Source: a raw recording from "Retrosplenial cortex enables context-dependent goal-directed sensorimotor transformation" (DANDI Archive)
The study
Thirsty head-fixed mice can lick for water within 1 s of a brief single-whisker deflection, rewarded in only one of two background noises (alternating every 20 trials); licking after a tone is always rewarded. The authors ask how context changes cortical activity flow from sensation to movement.

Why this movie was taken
It is one of many task sessions in calcium-indicator or control mice, not chosen for its content. Awake mouse RD054, left dorsal cortex through the cleared skull, widefield; GCaMP6f in layer 2/3 excitatory neurons (line inferred), brighter meaning more population calcium. One dF/F panel, -1.2% black to +3.4% white, each pixel's 25th percentile subtracted. Anterior right, lateral up, midline along the bottom. 200 frames, 0.15 s apart (15 raw frames averaged), 0-29.85 s; stated pixel size 27.8 µm, enlarged 2x. Pink noise, whisker unrewarded: whisker deflections at 2.9 s (first lick about 3.6 s, no water) and 17.4 s (no lick response); no-stimulus trial at 26.9 s (no lick response). Other movements are unlisted. Single cells are unresolved; smoothed; no haemodynamic, motion or bleaching correction here, so blood volume and movement may alter brightness. The top right corner is outside the brain.

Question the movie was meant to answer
Does cortical fluorescence change around whisker deflections, licking or the no-stimulus trial, where and when?

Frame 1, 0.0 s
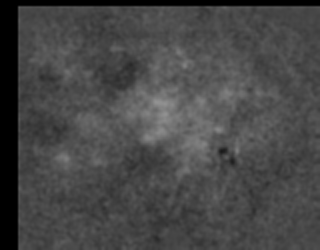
The dorsal cortex of this awake, thirsty mouse is in ongoing pre-stimulus activity, with calcium modestly raised in one broad territory and near baseline elsewhere. GCaMP6f brightens when calcium enters spiking layer 2/3 excitatory neurons, so each patch reports a pooled population, including its dendrites and axons, rather than single cells.

In mice generally, a whisker deflection travels through brainstem and thalamus to the contralateral barrel cortex, which excites secondary somatosensory and whisker motor cortex within tens of milliseconds. Frontal and tongue-jaw motor areas then help turn sensation into licking. The experiment asks how context gates that flow: here pink noise means a whisker deflection earns no water, so the mouse should withhold licking, yet it will lick after the first one.

That deflection is still 2.9 s away. The central cortex, probably sensorimotor, is mildly and patchily brighter, while a more posterior, lateral patch and strips toward the midline sit lower. This could reflect spontaneous activity, small whisker or limb movements, or the tail of an earlier event; one frame cannot decide. Blood volume could also contribute, and the tight dark-bright spots anteromedially look more like vessel or motion effects than local neuronal silence.

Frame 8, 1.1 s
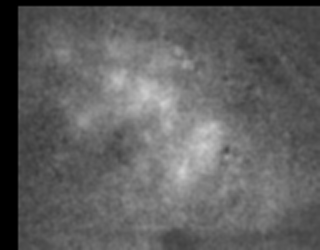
Spontaneous activity moves through separate cortical territories and then builds into a joint rise, well before the whisker deflection. Posterior populations, possibly visual or association cortex, brighten first, and together with a posterolateral patch, perhaps auditory, peak within about 0.3–0.45 s. Central-lateral cortex, plausibly including barrel cortex, climbs over the same 0.45 s and then holds. A more anteromedial patch, probably limb-related sensorimotor cortex, follows, peaks around 0.6 s, partly fades, and is as bright again at 1.1 s, when central-lateral cortex also reaches its highest level. Frontal cortex is only mildly raised, and it flickers up and down together with the midline from one 0.15 s step to the next, which may be movement more than firing.

Patches that come and go within a few tenths of a second in one place fit GCaMP6f reporting brief bursts of population spiking better than blood-volume change; in calcium-insensitive GFP mice imaged the same way, fast changes are mostly shared across the brain. Unlisted whisking or limb movement could drive the sensorimotor rise; internally generated, recurrently coupled activity is the alternative. The order alone does not show that one area excites the next.

The posterior-lateral patch that began low is now bright, so its low signal was transient. The tight anteromedial spots stay in place, which supports a vessel or motion origin.

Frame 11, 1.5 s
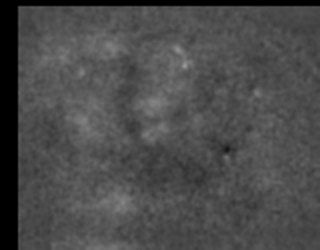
The joint sensorimotor burst ends, and cortex returns close to baseline within about 0.45 s, still 1.4 s before the whisker deflection. The anteromedial population, probably limb-related, dims sharply by 1.2 s and is nearly gone by 1.4 s. Central-lateral cortex, plausibly including barrel cortex, holds on longer and keeps only small islands of raised calcium at 1.5 s. A separate posterior patch also outlasts the anteromedial one, so the territories switch off at different times.

This speed fits spiking falling away while pumps and exchangers clear calcium and GCaMP6f releases it. Local inhibition, synaptic depression or the end of a small movement could have stopped the firing; the movie cannot separate these.

At 1.5 s the formerly bright anteromedial territory sits slightly below its surroundings. Firing there may be briefly suppressed, or activity-driven blood inflow may be absorbing light. Posteromedial cortex, possibly retrosplenial, is faintly brighter in this frame alone, too briefly to call a new event.

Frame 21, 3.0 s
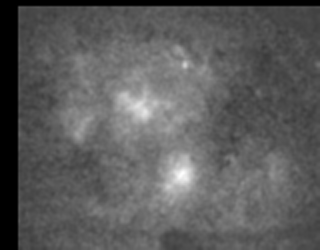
Just after the whisker deflection, a compact population in central-lateral cortex becomes strongly active, probably the barrel cortex representation of the deflected whisker. Its calcium was near 0.9% at 2.7–2.85 s and is 2.5% at 3.0 s, within about 0.1 s of the stimulus, as a focus slightly medial to the earlier patch with a weaker rise around it. In other mice trained to lick to a whisker, a deflection first excites primary and secondary whisker somatosensory cortex focally, and motor areas after that (PMC8285666). The timing and focus fit an evoked response, and comparable focal responses are absent in calcium-insensitive GFP mice after whisker deflections, although ongoing activity could add to it.

The anteromedial, probably limb-related, territory ignites between 2.2 and 2.5 s, about 0.4 s before the deflection, so its onset cannot be whisker-evoked; posture or limb movement, or spontaneous recurrent activity, could explain it. By 2.85 s it has lost almost half its brightness, and it then doubles in the same step as the barrel focus. The stimulus may therefore have rekindled it.

Frontal cortex close to anterolateral motor cortex, a region that helps plan licking, also steps up from 0.3 to 0.9% at 3.0 s, possibly early motor recruitment, with the first lick still about 0.6 s away.

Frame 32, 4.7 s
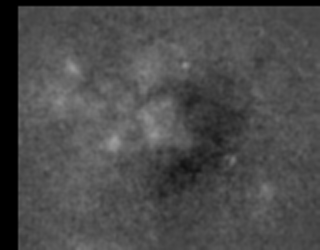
Activity shifts from the early sensory focus into a broad sensorimotor and frontal rise around the first lick, then collapses. The probable barrel cortex response weakens by 3.3 s, while frontal cortex near anterolateral motor cortex (ALM) holds the level it reached with the deflection and climbs further at 3.45 s, just before the lick at about 3.6 s. In other mice, secondary whisker motor cortex links whisker input to lick planning and frontal cortex holds the plan (PMC8285666), so this fits recruitment toward action. By 3.6 s the anteromedial, probably limb-related, population has expanded. Licking, whisking or posture could drive much of this: a dark patch at the anterolateral border appears at 3.45–3.6 s and the border edges shift at 3.9–4.1 s, as expected when jaw and body movement displaces the brain, and calcium-insensitive GFP mice also brighten broadly around licks.

Frontal cortex fades first. A strip joining central-lateral and anteromedial cortex persists to 4.1 s, then falls sharply by 4.3 s.

At 4.7 s a sensorimotor crescent sits well below its surroundings, partly where activity had been strongest, while a neighbouring island stays raised. Inhibition after the burst could silence firing there; delayed blood inflow absorbing light is equally plausible, about a second after the lick.

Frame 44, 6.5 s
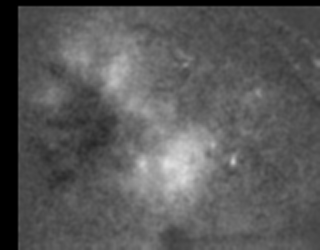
Cortex produces three further bouts of sensorimotor activity with no listed stimulus. By 5.0 s, calcium rises broadly across central cortex, including the former crescent, and more weakly in frontal cortex. Because the crescent brightens within 0.3 s, firing there was not durably silenced; slow blood inflow could still lie beneath, since its anterolateral part dims again by 5.3 s. Activity then contracts to a central-lateral population, plausibly barrel cortex, and falls to about a third by 5.4–5.55 s. That population rekindles in a single 0.15 s step at 5.7 s as a strip reaching posterolaterally, and is nearly gone by 6.2 s.

Between 6.2 and 6.5 s, the anteromedial, probably limb-related, population reignites strongly together with a band toward posterior-lateral cortex. Frontal cortex rises only slightly, unlike around the first lick. Sensory feedback from a limb or whisker movement would fit, and sharpened edges at the lateral border hint at brain motion, but spontaneous recurrent activity remains possible. Posterior cortex, possibly visual, is dim; the thin, branching dark line there at 6.2 s suggests that blood vessels contribute.

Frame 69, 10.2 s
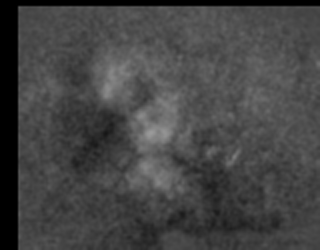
The cortex keeps cycling through bursts with no listed stimulus, as different populations take over. The anteromedial, probably limb-related, burst has largely gone by 7.0 s, while a strip across whisker somatosensory cortex stays active. That strip flares again at 7.2 s with the rest of sensorimotor cortex and weakly with frontal cortex, then shrinks to small foci by 7.7 s.

At 7.7 s a band along the midline brightens while a sharp dark patch opens at the anterolateral border. The border patch points to brain movement, and calcium-insensitive GFP mice also brighten along the midline when they lick, so this band is weak evidence for frontal firing. At 8.1–8.3 s, with the border patch back, activity spreads over the tongue and jaw sensorimotor territory and neighbouring frontal cortex. An unlisted lick or other orofacial movement would explain both signs.

The whisker strip reactivates as two foci by 9.0 s. It peaks at 9.3–9.45 s together with anteromedial cortex, in the strongest burst of this interval, and is already declining at 9.6 s. Whisker or limb feedback, or recurrent excitation, would fit; shifted lines at the lateral border at 9.3 s again indicate movement.

By 10.2 s only weak islands remain, and frontal cortex near the midline has fallen below its surroundings, through reduced firing or absorption by increased blood volume.

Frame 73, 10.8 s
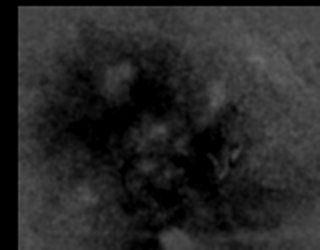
Activity in the central cortex collapses into a widespread depression below baseline, the deepest so far. The central-lateral and anteromedial islands hold on until 10.5 s, fade at 10.7 s, and by 10.8 s remain only as dim remnants within a dark territory stretching from posterior-lateral to anteromedial cortex. The outer cortex stays near baseline, so this is not a uniform loss of light.

A brief pause in ongoing firing, through inhibition or withdrawal of recurrent and thalamic drive, could unmask such a trough as GCaMP6f releases calcium. Blood inflow following the 9.3–9.45 s burst could also absorb light: arterioles in mouse barrel cortex dilate within 0.5–1 s of activation (PMC11369082), which matches the slower darkening already present at 10.2 s. The final drop, mostly within 0.3 s, does not by itself prove a firing pause, because calcium-insensitive GFP mice imaged the same way also show broad falls of 1% in 0.3 s. A combination of paused firing, blood and motion is likely.

Separately, a small anterolateral population, between tongue-jaw sensory and motor cortex, brightens by 10.5 s and elongates at 10.7 s before dimming. Its sharp edge leaves a vessel or motion contribution open.

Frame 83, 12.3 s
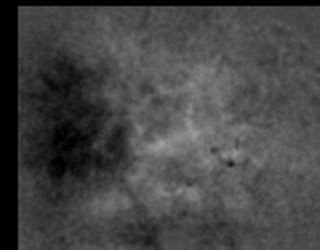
The cortex leaves its widespread depression in stages, with no listed stimulus or lick. A central population, plausibly part of somatosensory cortex, fires briefly at 11.1 s but is fading by 11.3 s, as posterior, possibly visual, cortex reaches its deepest trough, at the display's limit. An anterolateral population at the position of tongue and jaw sensory cortex then strengthens from 11.4 s to a plateau at 11.7–12.0 s while medial territory stays dim; small mouth or face movements could feed it. By 12.3 s calcium has risen across central and medial cortex within about 0.3 s, absorbing that patch into a broad, modest rise.

So swift a recovery could be renewed recurrent or thalamic drive, perhaps with a small movement or arousal change. Its breadth leaves room for blood and brain motion, since calcium-insensitive GFP mice also show broad rises this fast. The locally confined orofacial patch is firmer evidence of firing. Posterior cortex partly recovers at 11.6 s, darkens again by 11.8 s and remains low; paused firing or increased blood volume could hold it there.

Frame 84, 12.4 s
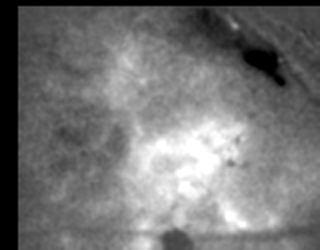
The anteromedial sensorimotor population ignites within a single 0.15 s step, turning the modest rise at 12.3 s into a burst that saturates the display. Its active foci partly surround a less active core, tongue-jaw motor cortex joins strongly, and central-lateral cortex, plausibly including barrel cortex, rises only moderately. No stimulus or lick is listed, but licks outside trials are not listed either. The spatial pattern nearly matches the one this same mouse showed in another session while licking for rewarded water (correlation 0.9), so a sudden lick-like orofacial or body movement is the likeliest driver, through motor commands and sensory feedback together.

Brain displacement probably accompanies it: a sharp dark patch and shifted edges appear at the anterolateral border. A narrow band along the midline also flares, but calcium-insensitive GFP mice brighten there too when they lick, so it may owe more to movement and large vessels than to frontal firing. The round spot on the midline is a fixed patch whose signal does not change; it only looks dark because its surroundings brighten. Motion would not readily produce the broad but patterned sensorimotor burst.

Posterior, possibly visual, cortex loses most of its trough in the same step, leaving small dim remnants. Resumed firing is possible, but a step shared by the whole brain could also carry blood and motion.

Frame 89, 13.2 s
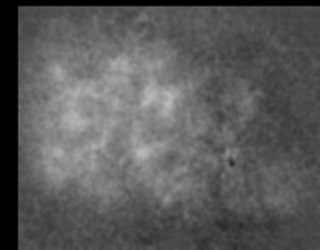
The anteromedial sensorimotor burst peaks and then shuts down, leaving posterior cortex as the more active territory. At 12.6 s firing fills most of the previously less active core, while a small posterolateral population, probably in secondary whisker somatosensory cortex, flares as strongly and then declines steadily to 13.2 s. Whisker movement or touch during a face or body movement could explain that flare, since this area is driven by the whiskers alongside barrel cortex.

The burst contracts from 12.8 s, drops steeply between 12.9 and 13.1 s and is well down by 13.2 s. The dark patch at the anterolateral border persists to 12.8 s, weakens at 12.9 s and is gone by 13.2 s. This parallel course supports a movement of about half a second driving the burst, although the brain's return to position could exaggerate the fluorescence drop.

Posterior, possibly visual, cortex had jumped up with the burst by 12.6 s and, unlike it, does not fall: it holds a steady plateau to 13.2 s. Arousal or visual feedback after movement could sustain firing there; rebound from the earlier pause is another possibility.

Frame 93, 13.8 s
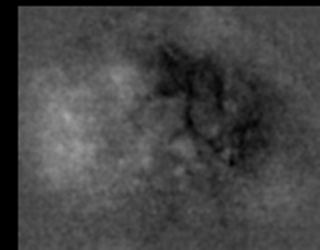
Blood vessels probably now shape much of the signal in sensorimotor cortex, about a second after the 12.4 s burst. From 13.3 s, thin dark lines appear in central and anterolateral cortex. They deepen stepwise and by 13.8 s join into a branching tree whose medial end lies by the persistent dark spot, strengthening that spot's vessel origin. In mouse barrel cortex, arterioles dilate within 0.5–1 s of neuronal activation (PMC11369082), and the extra haemoglobin absorbs excitation light and GCaMP6f emission. The branching shape and progressive onset fit that better than neuronal silence alone. Calcium-insensitive GFP mice grow similar dark trees about 1–1.5 s after licks, so no calcium change is needed to make one, although small brain motion could sharpen the lines. The broader darkening between branches could combine capillary filling with reduced firing.

Posterior, possibly visual, cortex remains active but contracts: its central-lateral neighbours, plausibly including barrel cortex, dim step by step, and a posterior patch remains. Frontal cortex near anterolateral motor cortex holds a weak plateau until about 13.65 s, then begins to fade.

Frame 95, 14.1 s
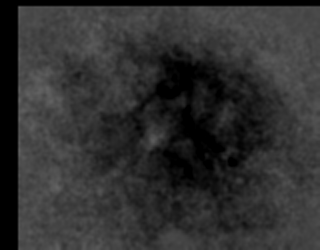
Posterior cortex now stops being the active territory, and the sensorimotor depression spreads into it. The posterior, possibly visual, population dims only modestly by 14.0 s, then loses nearly all its remaining rise by 14.1 s, as medial cortex also darkens. Outer cortex stays near baseline. A near-simultaneous drop within about 0.15 s fits firing pausing across connected areas, perhaps as arousal-linked or thalamic drive falls, better than blood volume alone.

Blood probably deepens the trough: the dark tree extends a posterior branch by 14.0 s, and by 14.1 s its medial trunk has thickened and the persistent spot enlarged. That trunk had partly faded at 14.0 s, so its darkening is not the steady progression that dilation alone would give; changing neuronal activity or slight brain motion must add to it.

One small central population, perhaps somatosensory, still stands out from its dark surroundings, probably through residual firing or less overlying blood.

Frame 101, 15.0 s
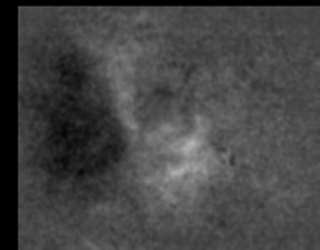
The sensorimotor cortex climbs out of its depression and becomes active again, while posterior, possibly visual, cortex stays suppressed, so the two territories have swapped roles since 13.2 s. The trough first deepens posteriorly at 14.3 s. The sensorimotor side then recovers gradually to 14.7 s as its dark vessel tree thins. This slower phase fits dilated vessels returning toward resting volume, probably alongside resuming firing.

A small medial population, perhaps in hindlimb or trunk cortex, brightens at 14.3 s and stays visible to 14.7 s. The fast phase follows: from 14.8 to 15.0 s the anteromedial, probably limb-related, population brightens strongly, together with a narrow strip running from secondary whisker somatosensory cortex along the posterior side of barrel cortex. Recurrent or thalamic drive, or a small limb and whisker movement, could explain this joint rise; no stimulus or lick is listed. A posteromedial patch, possibly retrosplenial, rises at 14.8 s and has largely faded by 15.0 s.

The sharp border between strip and trough suggests area-specific firing, although residual blood could deepen the posterior dimming.

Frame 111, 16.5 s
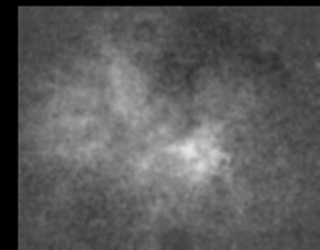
Posterior, possibly visual, cortex leaves its trough and joins a renewed sensorimotor rise, still 0.9 s before the second whisker deflection. Anteromedial activity first quietens by 15.5 s, while weak activity spans central-lateral cortex. By 15.8 s an anteromedial population reignites, now centred a little more laterally than the focus at 2.5 s and so perhaps forelimb cortex; a patch plausibly within barrel cortex has strengthened, and most of the posterior trough has filled. That local recovery within about 0.3 s favours resumed firing over slow blood clearance.

At 16.1 s two compact posterolateral populations, between secondary whisker somatosensory and auditory cortex, fire briefly; they weaken by 16.2 s and are gone by 16.5 s. Their focal, transient calcium suggests local bursts, with no listed trigger.

By 16.5 s posterior cortex, the strip along barrel cortex and the anteromedial focus are active together, probably through arousal, a body movement or recurrent drive. The sharp border patch that marked displacement at 12.4 s is absent, so a large movement is less likely here. Anterolateral cortex has darkened since 16.2 s; its dark lines suggest blood vessels contribute.

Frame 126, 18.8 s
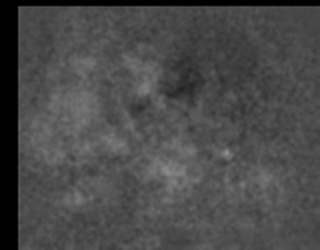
The second whisker deflection, at 17.4 s, drives a compact central-lateral population, probably barrel cortex, to near the display's limit in the very next step, 17.55 s, and it is still there at 17.7 s. The focus lies at almost the same site as after the first deflection, as expected for one stimulated whisker. Anteromedial cortex had quietened by 17.2 s, leaving mainly posterior, possibly visual, cortex active, so this response stands out from its surroundings more clearly than the first. A second compact focus in anteromedial cortex, perhaps forelimb, and frontal cortex near anterolateral motor cortex rise in the same step, too fast for these frames to order. Frontal cortex can thus activate without a lick response, although unlisted whisking may contribute.

The foci fade sharply by 18.0 s, as synaptic drive probably falls and calcium clears. At 18.3 s barrel, anteromedial and frontal cortex rise again briefly, while posterior cortex stays raised. Recurrent activity or a small body movement could explain this; the lateral border shows no displacement.

By 18.8 s activity has broken into weak islands. A small dark patch beside the former barrel focus could be delayed blood inflow, about 1.3 s after the deflection, or local suppression.

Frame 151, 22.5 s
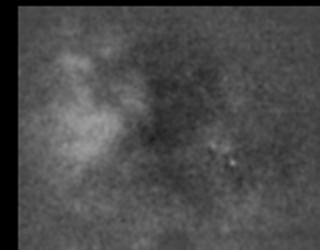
Cortex leaves the post-whisker period in a spontaneous succession of posterior and sensorimotor episodes, with no listed stimulus or lick. By 19.4 s the small dark patch seen at 18.8 s has given way to a trough running from central-lateral to anteromedial cortex. Its timing, 2 s after the deflection, allows delayed blood inflow, but the intervening 18.3 s burst could equally have produced it.

Posterior, possibly visual, cortex fires strongly by 20.0 s, with weaker anterolateral and frontal activity; by 20.7 s that gives way to scattered foci and a medial patch, perhaps hindlimb or parietal. From 21.3 s central-lateral activity builds, and at 21.45–21.75 s a strong rise spans barrel cortex and, most of all, tongue and jaw sensory cortex before falling by 21.9–22.1 s. A faint dark patch returns at the anterolateral border at 21.45 s, so a small orofacial movement is a plausible cause. At 22.5 s posterior cortex is active again while tongue-jaw and anteromedial cortex are depressed.

Part of the trough brightens and then darkens again within about 0.6 s, favouring changing firing over blood alone. Shifting arousal, small movements or competition through inhibition could drive the succession.

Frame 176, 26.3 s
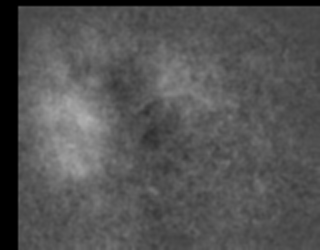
Suppression and activity now move quickly between cortical territories, while posterior, possibly visual, cortex repeatedly returns as the main active population, with no listed stimulus or lick. Posterior activity first gives way to suppression at 23.4–23.55 s, within a trough running through central to anteromedial cortex. At 23.7 s two posterior foci flash for a single step and vanish, and by 24.15–24.3 s most of the trough has filled and posterior firing has spread again.

At 24.6–24.75 s a population between tongue-jaw sensory and motor cortex fires strongly. By 25.1 s the same orofacial territory and neighbouring frontal cortex have sunk below baseline, while central cortex stays modestly raised; most of that trough has filled by 25.65 s. Such a drop, following within 0.3 s of the burst, is quicker than arteriole dilation, which takes 0.5–1 s in barrel cortex (PMC11369082), so local inhibition or withdrawn thalamic or recurrent drive is likelier at its onset, with blood able to prolong it. An orofacial movement ending could produce the sequence.

At 26.3 s, 0.6 s before the no-stimulus trial, posterior cortex and a patch between barrel and tongue-jaw sensory cortex are active. Frontal cortex is near baseline. The thin line along that patch's medial edge leaves a vessel contribution possible.

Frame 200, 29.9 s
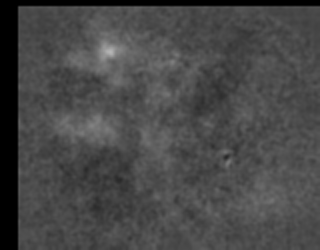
Sensorimotor cortex rises around the no-stimulus trial without any whisker deflection, then falls into another suppressed phase. At 26.9 s a population spanning barrel and tongue-jaw sensory cortex is bright as posterior, possibly visual, cortex quietens. Its anterior part was already raised at 26.3 s and its barrel part by 26.7 s, so the trial did not start it. Around 27.0 s it contracts to a small remnant near barrel cortex, much weaker than the compact focus at 17.55–17.7 s, and frontal cortex shows no recruitment, consistent with no lick response.

By 27.4 s much of this territory is depressed, and by 28.1 s a trough spans posterolateral to anteromedial cortex. Paused firing probably contributes, with blood inflow possible after the preceding activity. Sensorimotor firing modestly resumes by 28.7 s while posterior cortex stays low.

A compact population, perhaps parietal or medial higher visual, fires at 29.3 s, when a line at the lateral border suggests slight brain motion. At 29.55 s barrel, anteromedial and, more weakly, frontal cortex rise together, as in earlier unprompted bouts, and fade by 29.9 s. There a last compact population fires between secondary whisker somatosensory and auditory cortex, at the same site as at 16.1 s. Local recurrent or sensory drive could explain these.

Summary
Layer 2/3 excitatory populations across dorsal cortex fire in local bursts, which GCaMP6f reports as calcium. In mice generally, whisker input reaches barrel cortex through thalamus, then recruits motor and frontal areas. Here that evoked flow sits on strong ongoing activity. A joint sensorimotor burst rose by 1.1 s and ended by 1.5 s with no stimulus. After the 2.9 s deflection, a focus in probable barrel cortex was active at 3.0 s; frontal cortex near anterolateral motor cortex and anteromedial, probably limb-related, cortex then expanded around the first lick (3.6 s) before activity collapsed by 4.3 s. Unprompted bouts followed, several in tongue-jaw territory (8.1–8.3, 21.45–21.75 and 24.6 s). The strongest, at 12.4 s, came with signs of brain displacement and closely matched this mouse's cortical pattern during rewarded licking in another session. Widespread depressions came at 10.8 and 14.1 s. The 17.4 s deflection produced a compact response by 17.55 s at almost the same site as the first. Afterwards posterior, possibly visual, and sensorimotor episodes succeeded one another until the end. Recurrent drive, arousal and unlisted movement, including probable licking, shaped these states, with blood volume modifying the signal.

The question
Partly. Fluorescence rises focally in central-lateral, probably barrel, cortex after both deflections, in the first step after each (3.0 and 17.55 s), by about 1.6 and 1.9% at nearly the same site. Comparable foci are absent in calcium-insensitive GFP mice. Frontal cortex near anterolateral motor cortex steps up with each deflection and rises further just before the 3.6 s lick, so it is active with and without a lick response. The broader brightening around the lick is less specific, since GFP mice also brighten around licks, especially along the midline. Around the no-stimulus trial (26.9 s), barrel and tongue-jaw sensory cortex are raised, but from before the trial and more weakly. Spontaneous bursts (12.4 s) match or exceed evoked ones. With two deflections, one context, 0.15 s sampling and no motion or blood correction, this movie cannot establish a context effect or the order of areas.

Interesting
1. Posterior and sensorimotor cortex at times trade dominance (13.2, 15.0, 20.0–22.5 s), yet across the clip their signals correlate positively (0.4); the trade is relative to a shared brain-wide rise and fall. Switching between quiet and moving states, superimposed on a common movement or blood signal, could produce both. Correlate both regions with pupil, whisker and body video after removing the shared signal measured in GFP mice.

2. The 12.4 s burst matches the lick-time pattern of the same mouse (correlation 0.9) and came with a dark patch at the anterolateral border; the same patch marks 7.7 and 8.1–8.3 s. These may be unlisted licks or jaw movements. I am fairly confident of movement at 12.4 s, less of its kind, and not of the onset at 2.5 s. Align the lick sensor and jaw video to the patch, and map the limb and orofacial areas by stimulation.

3. A branching dark tree developed at 13.3–14.1 s, about a second after that burst, and GFP mice show similar trees after licks, so it is probably vessel dilation. Fast brain-wide drops of 1% also occur in GFP mice and prove little, whereas fast local changes away from the midline are rare there. The 25.1 s orofacial trough, local and within 0.3 s of a burst, is the better candidate for a pause in firing. Interleave isosbestic or green-reflectance imaging, and record spikes during troughs.

